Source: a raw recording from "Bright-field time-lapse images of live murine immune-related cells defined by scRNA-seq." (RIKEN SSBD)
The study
The depositors filmed single live mouse cells in bright field, then isolated each with an automated cell picker and profiled it by single-cell RNA sequencing, which gave its type. One set covers three cell lines (T cell, leukemia, hematopoietic progenitor); the other covers primary CD4+ T, CD8+ T and B cells from blood.

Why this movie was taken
It is one of many recordings made to pair a live cell's appearance with its sequencing-defined type; it was not chosen for any event. This cell was assigned to the leukemia line; the lines were apparently imaged as a mixture (inferred from the file name). Single greyscale panel, transmitted light, one focal plane, 20x objective, Nikon Ti2-E. There is no stain or reporter: brightness is optical contrast and depends on focus. 30 frames, 1 min apart, 0 to 29 min. The field is a 32 x 32 µm crop, enlarged 4x from 100 x 100 px (0.08 µm per pixel as shown), so fine detail is interpolated. The crop appears re-centred on the cell in each frame (inferred), so travel cannot be read. Contrast is fixed; no frames were dropped or averaged. No treatment is recorded; medium, temperature and substrate are unknown.

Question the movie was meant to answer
What do the outline, size and internal texture of this cell look like in bright field, and do they change over 29 min?

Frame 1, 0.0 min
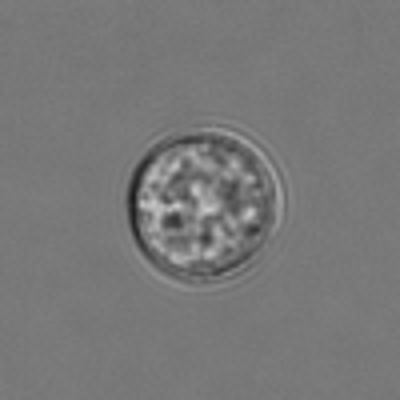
This is a single mouse leukemia-line cell; the record does not name the line, so whether it normally grows in suspension or partly attached is unknown. Its plasma membrane is backed by a contractile actin-myosin cortex, and in cells of this kind a large nucleus usually fills most of the volume, leaving a thin cytoplasm of mitochondria, vesicles and sometimes lipid droplets. When such a cell has no firm adhesion, cortical tension and internal pressure pull it into a sphere. The recording asks how stable its outline, size and texture are over 29 min, so that appearance can be paired with its sequencing-defined type; no stimulus is recorded.

The cell is now rounded and apparently intact, with a nearly circular edge about 12 µm across and no bleb, uropod or lamellipodium, so it shows no sign of polarised crawling. Its interior is densely granular, with bright and dark patches from structures that differ in refractive index, probably organelles and perhaps chromatin. Focus sets whether each patch looks bright or dark, so none can be named, and I cannot make out a nuclear boundary. The smooth edge argues against overt apoptotic blebbing, but one frame cannot establish viability. Roundness alone also does not indicate mitosis: no metaphase plate or furrow is visible, and unattached blood-lineage cells are often round in interphase too.

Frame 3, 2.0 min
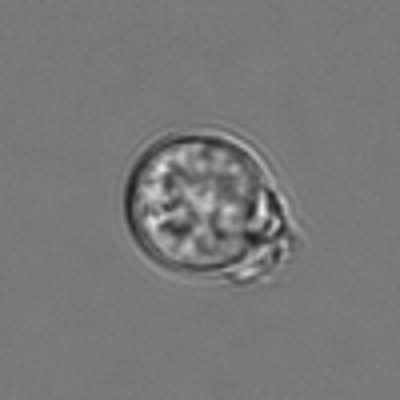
The cell has lost its symmetry, and one flank has probably begun to push out folded membrane. Fine striations first appeared just outside that flank at 1 min, and by 2 min they had given way to a strongly refractile cluster of folds or lobes a few micrometres across. The cell's edge on one side now runs straight into the cluster and tapers to a point, which favours the cell's own protrusion over something merely lying beside it. In other blood-lineage cells, local actin assembly raises ruffles like these within a minute or two; blebbing, where pressure lifts membrane off a weakened cortex, would usually give smoother, rounder bulges. A fragment that drifted in and stuck remains possible, since the 1 min striations could be its out-of-focus fringes.

The rest of the cortex stays smooth and rounded, and the interior stays granular, so the change is local. Without travel information, one-sided protrusion does not show crawling.

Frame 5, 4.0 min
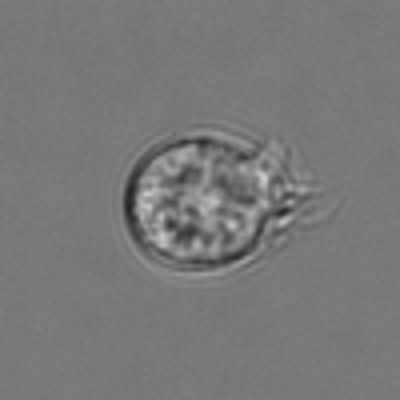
The cell keeps its single active pole and appears to be remodelling it, probably through continued actin assembly and folding of the membrane there. At 3 min the body tapered along a straight flank into a compact refractile knot, and by 4 min this had opened into a broader ruffled protrusion, about 5 µm wide at its base, with fine points reaching outward. The dark cell edge now bends outward at one side of the base and is interrupted across it, suggesting that cytoplasm continues into the protrusion. That weakens the stuck-fragment explanation without excluding it.

Between 2 and 3 min the protrusion shifted by roughly 40° around the cell, then partly back. The granule pattern and its darker patches stayed in place meanwhile, so the ruffling site probably moved along the cortex and was not carried around by a turning cell. The opposite cortex stays smooth, arguing against general blebbing. Whether this pole is a leading edge or a uropod-like rear cannot be decided without the direction of travel.

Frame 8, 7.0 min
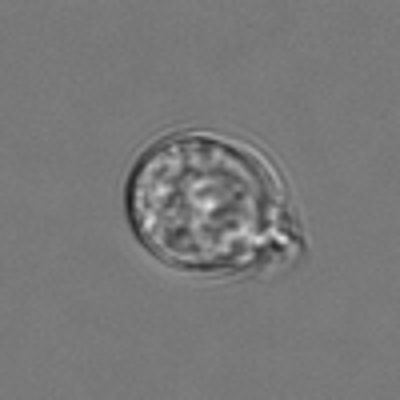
The cell's protrusive pole is not a permanent structure: it disappeared and re-formed within about three minutes. By 5 min the ruffles were gone and the body was rounder, about 12 µm across, with only slight irregularity on that flank. At 6 min a faint protrusion rose again on the same side, and by 7 min the body tapers into a compact refractile knot placed further around the cortex.

Probably the actin supporting the folds disassembles, cortical tension pulls the membrane back, and assembly restarts nearby. The rounder body at 5 min fits cytoplasm being drawn back, but the protrusion could instead have tipped above or below the focal plane. A bright spot near the cell's centre held its place from 5 to 6 min, arguing weakly against a large roll then, though a round cell can focus light there itself.

Beside the knot the edge now looks double, perhaps a thin membrane sheet or a focus fringe. The opposite cortex stays smooth, so protrusion remains confined to one side.

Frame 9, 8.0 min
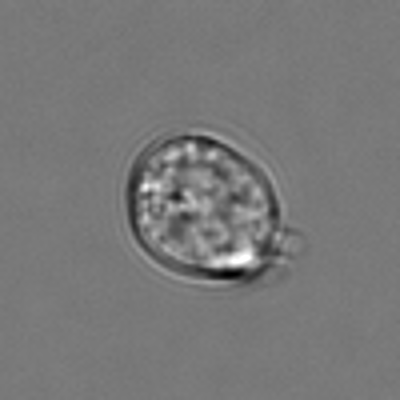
The cell has largely taken down its refractile knot within a minute, while the same flank stays active. Only a faint, pale lobe about 2–3 µm across remains outside the body, and the dark cell edge is now nearly continuous across its base. Probably the actin-supported folds collapsed or were drawn in, leaving a thin remnant of membrane; the lobe could also be a small bleb, or a protrusion tilted out of focus.

Just beside it, the cortex has gained an intense bright and dark pair about 4 µm long. This may be membrane folded back against the body or cytoplasm packed there, but a tilted edge could bend light the same way. The double edge seen at 7 min is gone, and that side is now slightly flattened, so either a thin sheet was withdrawn or the fringe was optical.

The granules have also rearranged and the central bright spot has vanished, consistent with rolling, organelle movement or a focus change. The far cortex remains smooth.

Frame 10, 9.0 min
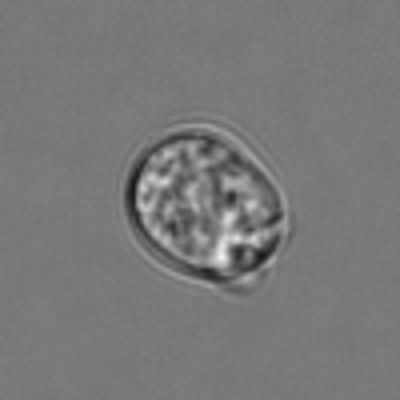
The cell has largely drawn its outer lobe in, or folded it against the body, and its active pole is now a blunt, bulging corner rather than a projecting knot. The pale lobe is gone from its earlier place; only a faint sliver about 3 µm wide remains outside the edge, slightly further around the cortex.

Within the outline, a dark patch about 3–4 µm across with a small bright centre has replaced the intense bright and dark pair. A bright band borders it, and a short dark line runs inward from the edge beside it. Most likely, membrane folds now overlap the body or a cytoplasmic lobe is pressed against it, with the line marking the seam. A ruffle closing over fluid into a macropinosome is possible, but one focal plane cannot distinguish a vacuole from a fold lying above or below the cell.

The adjoining side has flattened further, so the body tapers toward this pole, while the far cortex stays smooth. The granules have again rearranged, so partial rolling could have brought the protrusion over the body.

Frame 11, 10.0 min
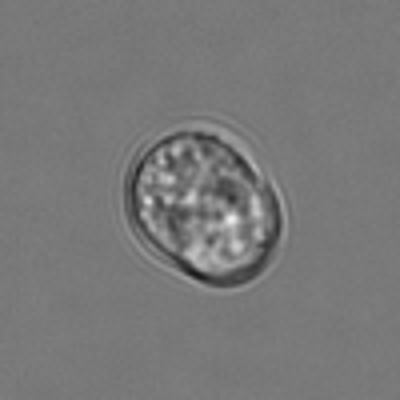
The cell has replaced its folded, projecting pole with a broad, smooth bulge, as if the membrane folds had opened out and cytoplasm had filled in behind them. The outer sliver and the dark patch with its bright centre are gone. An even, granule-poor rim about 1–1.5 µm thick now lies beneath the rounded edge there. At one shoulder the dark cell edge breaks and steps outward, while on the other side a shallow concavity leads into the bulge. The body is now the most elongated it has been, about 12.4 by 9.6 µm between its dark edges, but it was nearly as long at 8 and 9 min, so the whole cell had already been drawn out toward this pole while the folds were still there.

In other blood-lineage cells, such a clear rim can be a dense actin layer that excludes organelles or a broad bleb where membrane has lifted from the cortex. The smooth contour and stepped edge fit a bleb better than the earlier ruffles did, so both modes may operate here. The patch's loss within a minute favours a transient fold over a lasting vacuole. The fringes and granule pattern changed too, so refocusing may contribute.

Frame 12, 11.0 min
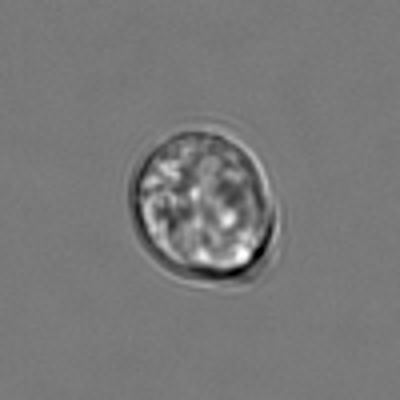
The cell has begun to draw its broad bulge back in, but it is not yet round: the body is still oval, about 11.7 by 9.9 µm between its dark edges, and the bulge keeps roughly two thirds of its height. The even, granule-poor rim has given way to an intense, narrower dark edge, with bright granular material now close beneath it. The shallow concavity beside the bulge has largely filled out, while the stepped shoulder remains, smaller and further toward the pole. Just outside the dark edge, a faint wedge about 1 µm thick is probably leftover membrane or a thin fold.

In other cells, a bleb expands for 10–30 s and is then retracted over 1–2 min, probably as a cortex re-forms under its membrane and myosin contracts it [PMC4632591]. This partial withdrawal within a minute fits, but so does collapse of an actin-rich lobe. The darker edge is not evidence of cortical actin, since curvature and focus can also darken it.

Two bright spots and a dark patch near the cell's centre roughly kept their places, which argues against a large roll in this minute and supports real retraction.

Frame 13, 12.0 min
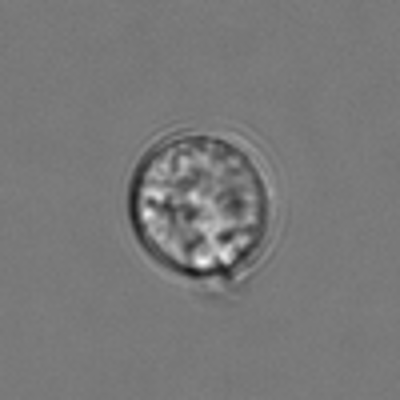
The cell has finished drawing in its bulge and now rounds up to about 11 µm across, but the active pole keeps a small spur. The stepped shoulder is gone, and the thick dark edge has thinned and broken into a dark point about 1 µm long, with a faint, pale veil reaching roughly 1–2 µm beyond it. A short dark notch runs inward from the point between two bright granular patches, and the edge beside it is straighter. Most likely, retracting membrane has gathered into a crease or stalk, with a thin fold still outside; the veil could equally be a new ruffle starting, or a protrusion out of focus.

The granule pattern, including the central bright spot and the dark patch toward one flank, turned by only about 10°, in the same direction as the pole shifted. A small turn of the whole cell may therefore have carried the pole along, but a large roll is unlikely. Extra fringes around the cell suggest a small focus shift, so the slightly smaller outline is not evidence of volume loss. The far cortex remains smooth.

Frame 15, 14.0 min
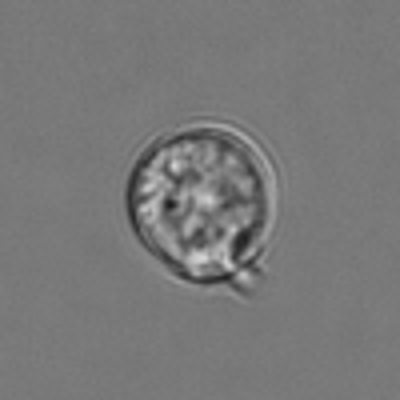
The cell has pushed out a new protrusion at its active pole, so the rounding at 12 min was a pause rather than the end of activity. At 13 min the spur had shrunk to a dark point on a nearly circular edge, with only a faint line outside. By 14 min a refractile knob about 2–3 µm across stands there, with fine dark edges flaring outward. This looks more like the earlier folded ruffles than the smooth bulge at 10 min, and probably reflects renewed actin assembly, although an existing fold could have tipped into focus.

Just inside the edge, the dark patch present at 12 min became a sharp, bright-bordered spot at 13 min, then a dark oval about 2.5 µm long beside the knob's base. It could be a fluid-filled vacuole, perhaps a macropinosome, a deep membrane infolding or an overlapping fold. Its persistence makes a vacuole more plausible than at 9 min, but no uptake is visible. The far cortex stays smooth.

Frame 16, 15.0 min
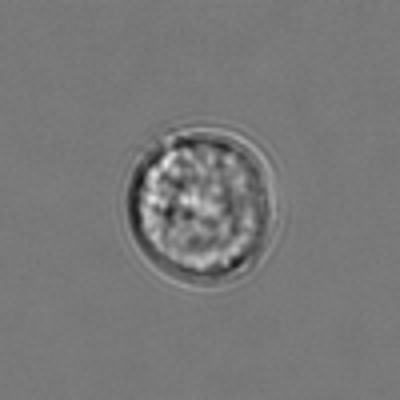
The cell has taken its knob down within a minute and rounded to about 11–11.5 µm, repeating the earlier protrude-and-withdraw cycle. Only a dark point about 1 µm long remains at the pole, with a thin pale sliver outside it, probably a crease where membrane was gathered in. A dark spot left of the cell's centre nearly kept its place, so a large roll is unlikely. The wider rim and stronger fringes around the cell indicate a focus shift, however, so part of the protrusion may simply be out of focus.

The dark oval beside the knob's base has gone too, which weakens the vacuole reading at 14 min and favours a fold or infolding tied to the protrusion.

For the first time the far cortex is interrupted: nearly opposite the old pole, a pale gap about 1 µm wide breaks the dark edge, with a small bright spot just outside. This may be a small new fold or bleb starting there, but one frame cannot separate that from an optical effect.

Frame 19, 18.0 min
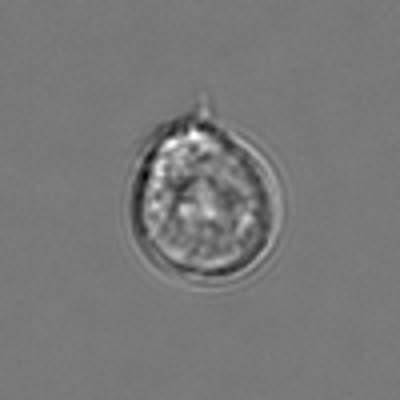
The cell has moved its protrusive activity to nearly the opposite side of the cortex. The pale gap seen at 15 min was probably the start of this, because a refractile knob had risen there by 16 min while the crease at the old pole was fading. Dark spots left of centre stayed nearly in place during that minute, so a new site is likelier than a large roll. A bright band about 3.5 µm long inside the knob's base was gone by 17 min, again favouring a transient fold over a vacuole.

By 17 min the knob had opened into a ruffled fringe with fine points, as at 4 min, probably through local actin assembly. The fringe has now collapsed to a single spike about 2 µm long, and the body tapers toward it, about 12.5 by 11 µm. The spike could be a filopodium, a membrane tether or a ruffle seen edge-on.

A dark arc now borders a smoother central area, possibly the nuclear edge, though focus could produce it.

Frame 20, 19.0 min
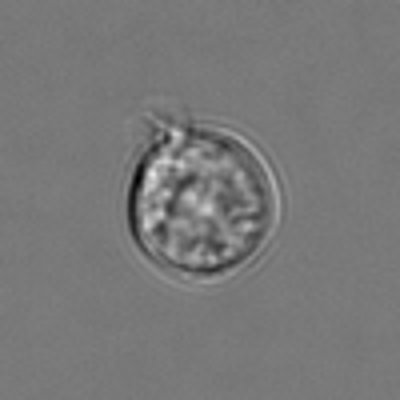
The cell has pulled its tapered end back into the body while keeping a thin protrusion, so taper and spike are separable. The outline has rounded from about 12.5 by 11 µm to nearly 11.7 µm each way, probably as cortical tension drew cytoplasm inward. The spike, now about 2.5 µm long, slants from a base roughly 3 µm further around the cortex, within a faint veil that may be an out-of-focus ruffle.

At its base, a bright gap about 1 µm wide interrupts the dark edge beside a dark point and leads inward, suggesting a narrow cytoplasmic neck or a membrane crease. The two central bright spots stayed close to their places and did not turn with the spike, so whole-cell rolling is an unlikely cause; the old spike may have slid along the cortex or been replaced by a new one.

The dark arc left of centre also persists, modestly strengthening the nuclear-edge reading, though organelles could form it. The rest of the cortex stays smooth.

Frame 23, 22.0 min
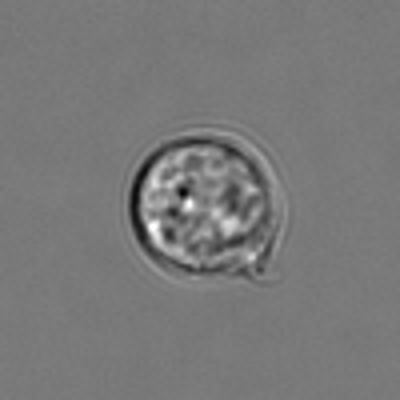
The cell has withdrawn one protrusion, rounded up, and made another on nearly the opposite side. By 20 min the spike and veil were gone, but the body still bulged broadly and smoothly, by about 1 µm, toward where they had stood, leaving it oval at about 11.8 by 10.3 µm between its dark edges. Folds thus gave way to a smooth bulge before rounding, as at the first pole from 8 to 12 min. By 21 min the body was nearly circular, about 11.5 µm across, and the edge looked doubled at the future site, perhaps an early fold. By 22 min the body tapers there to a dark point with a fine thread reaching about 1–1.5 µm outward, probably membrane pushed out by local actin assembly, or a tether.

A dark spot left of centre held its place from 20 to 22 min, so a turn of the cell did not bring the new point round. It stands close to where the knob rose at 14 min. Individual protrusions are therefore short-lived, but the cell can return to a region of cortex it has used before, with neither end lasting as a front or rear.

A dark line separates a thin, pale wedge behind the point from the granular interior; it could be a nuclear or organelle boundary, or a fold. The arc noted at 18–19 min has broken into separate dark spots, which weakens its nuclear-edge reading.

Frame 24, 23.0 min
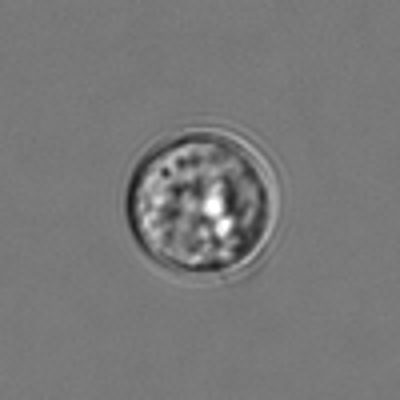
The cell has withdrawn its point within a minute and rounded to about 11 µm, much as it did at 5, 15 and 21 min. The fine thread and the pale wedge behind the point are gone, and the dark cell edge is almost continuous. The wedge disappeared along with the point, so it was probably cytoplasm or folded membrane belonging to the protrusion; a nuclear or organelle boundary now looks less likely. Only a tiny dark speck remains just outside the edge, further around the cortex, perhaps the tip of a leftover fold.

Cortical tension probably pulled the membrane in as its actin support disassembled. A broad dark zone beneath the former site could be material packed there, or a shadow from a tilted edge. Near the centre, two intense bright spots now stand out. The dark spot left of centre has weakened but keeps its place, as does a dark patch on the active side, and the granule pattern as a whole is well preserved. That argues against a large roll; a focus shift or local organelle movement could explain the changed brightness, and could hide a protrusion tilted out of the plane.

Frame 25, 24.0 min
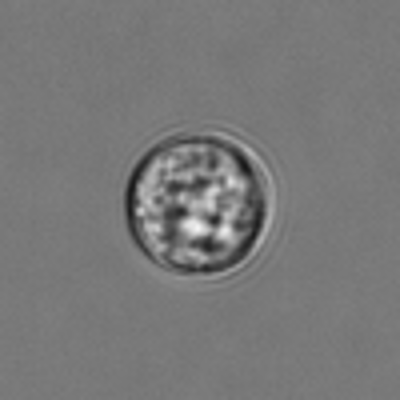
The cell stays in its rounded state, with no protrusion in focus: the body is nearly circular at about 11 µm, and the tiny speck left outside the edge at 23 min has gone. Probably the last fold has been drawn in and cortical tension now dominates around the whole outline, although a protrusion above or below the focal plane would be missed.

The interior has changed more than the outline. The broad dark zone beneath the former protrusion has narrowed, and bright granular material now lies closer to that edge. This could be organelles spreading back into the region, or the loss of a shadow as a tilted edge levelled. One of the two intense bright spots has been replaced by a broader patch about 2 µm away, while the other stayed near its place but dimmed. Two dark patches above the centre roughly held position, so local organelle movement or refocusing is likelier than a large roll.

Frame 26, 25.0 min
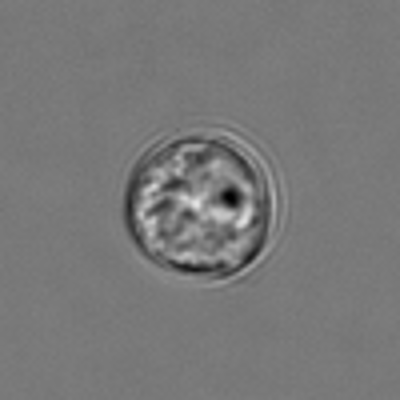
The cell remains rounded at about 11–11.5 µm, but a compact, very dark spot about 1.5 µm across now stands roughly 3 µm inside one flank, with bright patches curving around its inner and outer sides. A weaker dark patch occupied nearly the same place at 22 and 23 min and was not evident at 24 min, so this may be an interior structure returning to a plane where it bends light more strongly, such as a vacuole, a droplet or part of the nucleus. A fold or spike on the upper or lower surface seen end-on, like the spot that vanished with its protrusion at 9–10 min, could look the same; in that case protrusion may have continued out of the focal plane while the outline looked quiet at 24 min.

At the lower end of the flank beside the spot the outline steps outward, probably a shallow bulge in the region of cortex that protruded at 14 and 22 min. Much of the granule pattern has changed within the minute, although one dark patch above and left of centre roughly held its place. A small tilt, organelle movement and refocusing all remain possible; a large roll is less likely.

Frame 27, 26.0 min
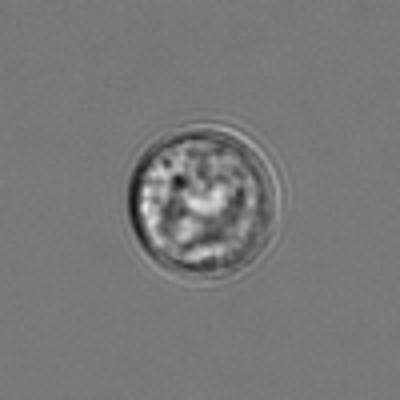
The cell stays rounded at about 11.5 µm while the feature near its flank loses contrast. The very dark spot seen at 25 min has become a weaker, smaller dark patch that stays within about 1 µm of the same place, slightly nearer the edge. Because a dark patch also stood there at 22–23 min, its fading looks more like a lasting interior structure changing focus than a surface fold being withdrawn, although one plane cannot settle this.

On that flank, a smooth, granule-poor crescent about 1 µm thick now lies outside the granular interior, and the outward step at its lower end has merged into the contour. The bulge may have spread into a shallow bleb or thin membrane sheet, as the pole perhaps did at 10 min. However, this flank has had the paler edge and the opposite one the darker edge in most frames since the start, probably from uneven illumination, so the crescent is weak evidence for a bleb.

The dark patch above and left of centre kept its place but became compact, arguing against a large roll. Bright material has gathered into a curved central patch, through either organelle movement or focus.

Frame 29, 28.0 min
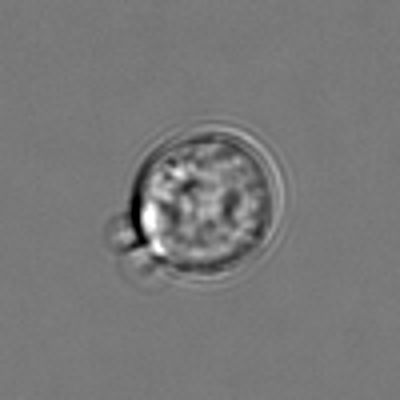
The cell has resumed protruding, this time on the flank nearly opposite the clear crescent seen at 26 min. At 27 min the dark edge there thickened over a bright inner band, with faint fringes just outside. By 28 min two pale, rounded lobes, each about 2–3 µm across, stand outside it, separated by a dark line that meets the body edge. Two dark patches in the interior stayed nearly in place, so a large roll did not carry an old protrusion into view.

The lobes could be paired blebs, or one actin-supported ruffle creased in the middle. Their smooth outlines and the dark edge still crossing beneath one lobe favour blebs, but an out-of-focus ruffle could look similar. The bright band inside, now about 4 µm long, may be packed cytoplasm or light bent by the deformed edge.

The 26 min crescent had largely gone by 27 min, so it was a brief bulge or a tilt effect. The remaining cortex stays smooth and the body round, about 11 µm across, so this is still local activity rather than generalized blebbing.

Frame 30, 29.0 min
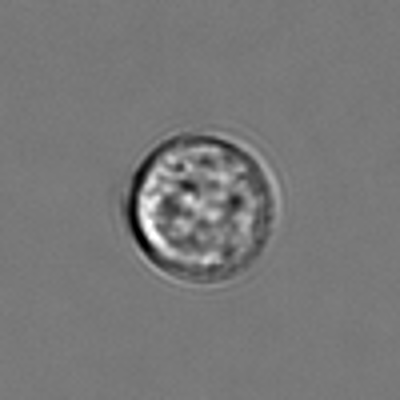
The cell has withdrawn both lobes within a minute and ends the recording rounded, about 11.5 µm across, with a continuous edge where they stood. Cortical tension probably drew the membrane back, either as a cortex re-formed beneath blebs or as a ruffle's actin disassembled. Three dark patches in the interior turned together by only about 10°, so a large roll did not hide the lobes, though tilting out of focus remains possible.

The bright band inside that flank outlasted the lobes and now forms a smoother, longer arc beneath the dark edge. Because it also preceded them at 27 min, it is more likely light bent by the curved or tilted cell edge than cytoplasm packed behind the lobes.

Over 29 min the cell repeatedly returned to a near-sphere after brief protrusions, without dividing, fragmenting or keeping a lasting front. The protrusions were not placed evenly: most up to 14 min, and the point at 22 min, rose from one region of cortex, those from 16 to 20 min from nearly the opposite region, and the last from a third. The near-sphere is the form this cell relaxes to, but any single image could catch a temporary ruffle or bulge.

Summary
This leukemia-line cell keeps relaxing to a near-sphere, probably because cortical actomyosin tension and internal pressure outweigh any adhesion, and short-lived local protrusions repeatedly disturb that shape. It began round, about 12 µm across (0 min), then raised a refractile cluster of folds on one flank (2 min) that opened into a ruffled protrusion (4 min). That pole was withdrawn and rebuilt several times: round at 5 min, a knot at 7 min, a blunt folded corner at 9 min, a smooth bulge on a clearly elongated body at 10 min, still oval at 11 min, round at 12–13 min and a knob at 14 min. From 15 min activity moved to nearly the opposite cortex, giving ruffles at 17 min, a spike at 18–19 min and a smooth bulge at 20 min. A point formed back near the first pole at 22 min, and paired lobes on a third flank at 28 min. Between episodes the cell rounded up, including at 15, 21, 23–24 and 29 min. Folded forms suggest actin-driven ruffling and smooth ones suggest blebbing, but neither actin nor myosin was imaged.

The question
The movie answers this partly. Outline is answered best: the cell is near-circular in about half of the frames, is briefly distorted on one side (2–4, 7–11, 14, 16–20, 22, 28 min; most elongated at 10 min, about 12.4 by 9.6 µm) and often recovers within a minute or two. Size shows no clear trend: the rounded body stays about 11–12 µm across, and differences that small fall within focus uncertainty, so volume change is not established. Texture stays densely granular throughout. Its fine pattern changes from minute to minute, most between 23 and 26 min while the outline was quiet, but several dark patches keep nearly the same places from about 8 to 29 min, apart from turns of about 10°. A large roll is therefore unlikely over that time, and much of the flicker is probably focus, small tilt or local organelle movement. No nucleus or organelle can be identified, and protrusions above or below the plane would be missed. The round form should not be taken as typical of the label: other cells assigned to the same line and filmed the same way include ones that are elongated and tailed.

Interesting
1. Protrusive sites move, notably to nearly the opposite side at 15–16 min while interior patches stayed nearly in place, yet they are not scattered evenly: most arose in one region up to 14 min, and one returned there at 22 min. This could mean weak, switchable polarity with preferred cortical regions. I am fairly confident that sites change on a cell that is not rolling, less so about the cause. Volumetric imaging of an F-actin reporter with a nuclear marker would test it.

2. Folded ruffles (4, 14, 17 min) and smoother bulges (10, 20, 28 min) may be two protrusion modes in one cell. Twice, folds or a spike gave way to a smooth bulge at the same pole before rounding (8–12, 17–21 min). My confidence is low to moderate. Imaging membrane and F-actin together would help, since a new bleb should initially lack cortical actin; myosin II inhibition should mainly reduce blebs, and Arp2/3 inhibition should reduce ruffles but might add blebs, as partial Arp3 loss does in T cells [PMC7028084].

3. Dark, bright-bordered spots appeared near protrusions (9 min; 12–14 min) or without one in focus (25 min). The first two disappeared with the adjoining protrusion and are probably folds or infoldings, although the second lasted at least two minutes and could be a vacuole. The third stood where a weaker dark patch is seen before and after it, so it is more likely a lasting interior structure passing through focus. My confidence is low. Fluorescent dextran uptake with z-stacks would distinguish them.

